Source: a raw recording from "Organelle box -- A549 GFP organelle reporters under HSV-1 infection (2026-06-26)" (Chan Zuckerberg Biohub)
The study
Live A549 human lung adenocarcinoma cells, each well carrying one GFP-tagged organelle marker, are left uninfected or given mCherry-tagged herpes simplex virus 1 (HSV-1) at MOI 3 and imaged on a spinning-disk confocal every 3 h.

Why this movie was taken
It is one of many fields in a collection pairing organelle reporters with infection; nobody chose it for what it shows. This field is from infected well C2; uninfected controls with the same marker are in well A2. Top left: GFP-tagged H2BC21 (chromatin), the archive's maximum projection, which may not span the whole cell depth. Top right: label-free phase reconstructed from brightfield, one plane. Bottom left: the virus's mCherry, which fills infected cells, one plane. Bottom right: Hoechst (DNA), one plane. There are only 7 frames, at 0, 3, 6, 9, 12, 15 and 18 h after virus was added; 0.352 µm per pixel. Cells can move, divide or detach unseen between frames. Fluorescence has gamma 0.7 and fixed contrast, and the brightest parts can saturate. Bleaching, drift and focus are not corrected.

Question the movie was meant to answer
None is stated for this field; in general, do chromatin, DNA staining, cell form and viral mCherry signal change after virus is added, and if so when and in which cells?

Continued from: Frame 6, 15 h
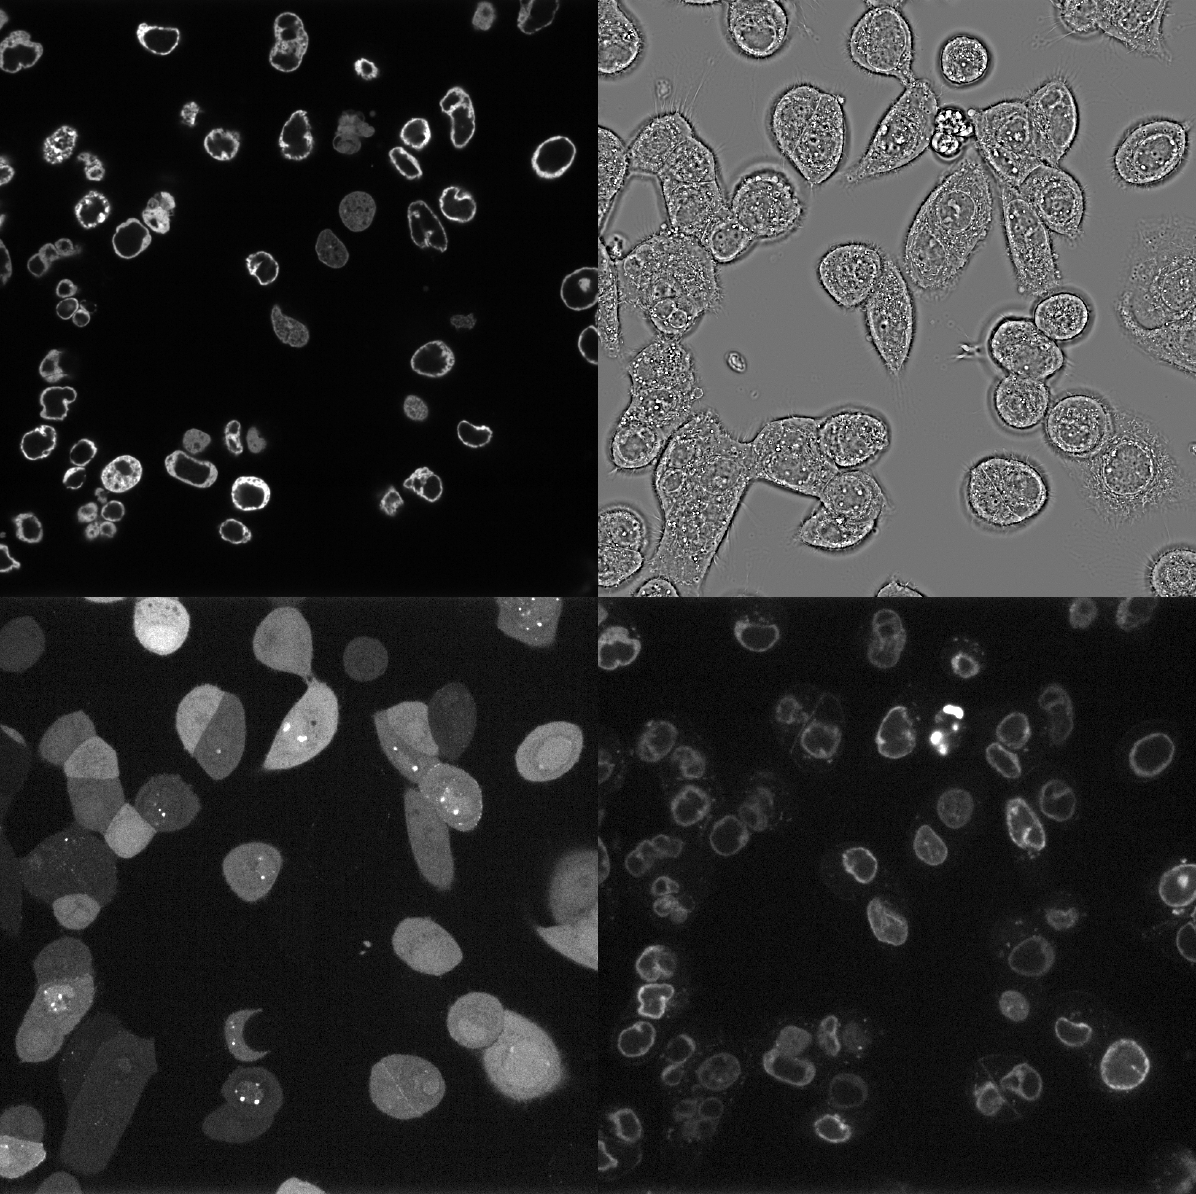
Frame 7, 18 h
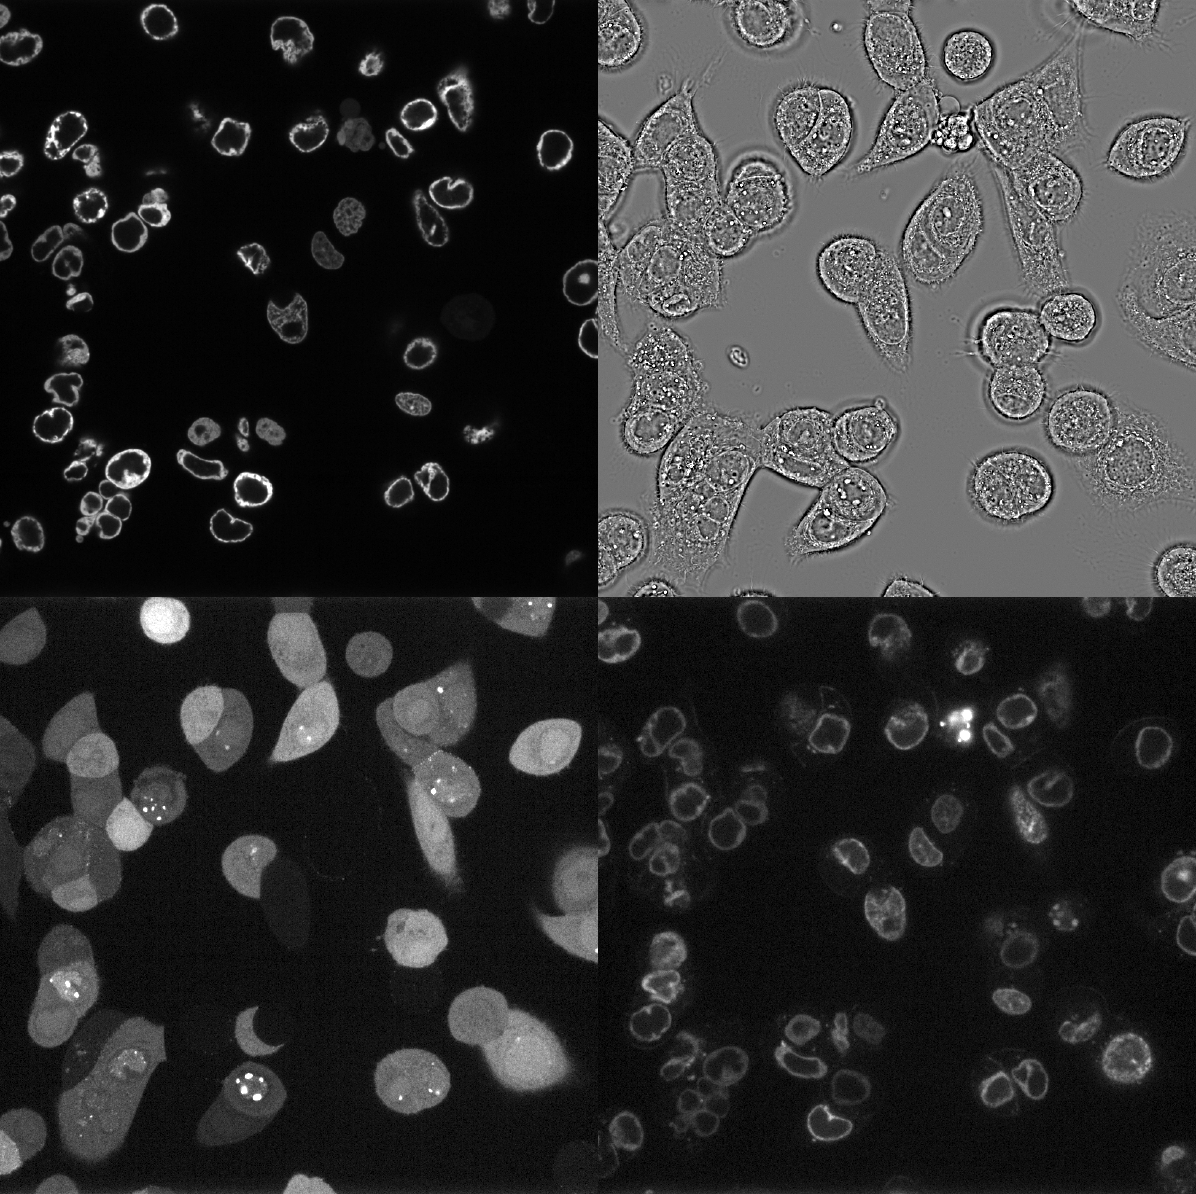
HSV-1 is now probably taking over the spindle-shaped cell, one of the last holdouts. It has gained faint mCherry while its textured nucleus has become notched and filled with holes, a pattern that Hoechst also shows. Its 15 h resistance therefore looks like delay. The central pair remains mCherry-negative inside, although faint mCherry specks line its outer edge. One of its nuclei has become honeycombed with small holes, which could be early compartments or nucleoli.

In the lower island, mCherry has risen about threefold in the spread outline and its multilobed nucleus has swollen into larger H2B-rimmed chambers, supporting continued compartment growth. In the large nucleus beside it the holes have given way to one wide cavity, and a bright mass of mCherry matches that cavity's notched shape. At right, the late cell that contracted by 15 h has spread again with strong mCherry.

Other nuclei are failing. In a strongly positive cell at right, the H2B rim has collapsed into ragged clumps, yet mCherry is retained, so its membrane probably remains sealed. Nearby, a cell rounded since 0 h and still without clear mCherry has lost its compact nucleus: H2B is faint and diffuse across the cell, while Hoechst forms scattered spots. This suggests nuclear breakdown during death, whose link to infection is unresolved. mCherry foci have enlarged again in some cells.

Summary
HSV-1 expresses its genome inside the host nucleus, where growing replication compartments are known to press chromatin outward (PMC6832731). At 0 h these A549 cells had no detectable viral mCherry, and most nuclei were textured ovals in H2BC21-GFP. By 3 h several cells had rounded, still without mCherry; by 6 h rounding was widespread, a minority showed weak mCherry, and a few nuclei were already hollow. By 9 h expression had reached much of the field, and about a third of measurable nuclei held H2B rims around one or more cavities. By 12 h this was the common state, with Hoechst following H2B, and it reached about two thirds by 15-18 h. Cavities carried more mCherry than the surrounding cytoplasm, so they are not cytoplasmic folds. Late cells were recruited at 15 h, and the spindle-shaped cell joined at 18 h. Infection was therefore strongly asynchronous, and a central pair remained mCherry-negative. Some rounded infected cells flattened again, one by 9 h. By 18 h one infected nucleus had collapsed while its cell retained mCherry. Replication compartments probably explain the hollowing, but none was labelled.

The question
Largely answered. All four readouts change. Rounding comes first, in several cells at 3 h and widely at 6 h; mCherry appears at 6 h, spreads by 9 h and strengthens through 18 h. Chromatin hollowing begins in some cells by 6 h, passes half of nuclei by 12 h and occurs mainly in mCherry-positive cells; the 9 and 15 h frames show this best. Uninfected A2 fields show neither lasting rounding nor hollow nuclei: cells spread, divide and cover more substrate, whereas here no clear mitotic figure appears from 3 h on and nuclear number does not rise. Fields from C2 and another infected well, B2, repeat the rounding and hollowing. Hoechst reproduces the rims, so DNA and histone move together. Its dimming at 3 h matches uninfected cells and is dye loss or bleaching, but by 6 h it exceeds theirs for an unknown reason. The movie cannot show that infection caused the mCherry-negative deaths, two of which began in cells already rounded at 0 h, nor can 3 h sampling time onset or follow every cell securely.

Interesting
MCherry foci are of uncertain kind. In a rounded lower-island cell at 15 and 18 h large ones lie within the H2B rim, and they might be intranuclear assemblies. Across all positive cells, however, foci lie over nuclei about as often as area predicts, and less often in B2, so many are probably cytoplasmic; confidence is moderate. Z-stacks with lamin and capsid or ICP8 staining would decide.

In the lower island from 12 to 18 h, an mCherry-positive crescent cups a rounded, mCherry-negative cell whose chromatin is still textured, beside a small, deformed nucleus. This could be cell-in-cell engulfment or simple overlap. The shape is clear, and similar crescents appear in other infected fields, but engulfment is uncertain; membrane dyes in 3D would test it, and following the inner cell would show whether it is protected.

Some nuclei hollowed before clear mCherry, notably in the lower island at 12 and 15 h. Replication may precede detectable reporter, or cavities may arise otherwise; none formed in uninfected fields, which favours infection. I am fairly sure of the order, not the cause. Faster imaging with ICP4 and ICP8 reporters, with and without a viral polymerase inhibitor, would separate these.

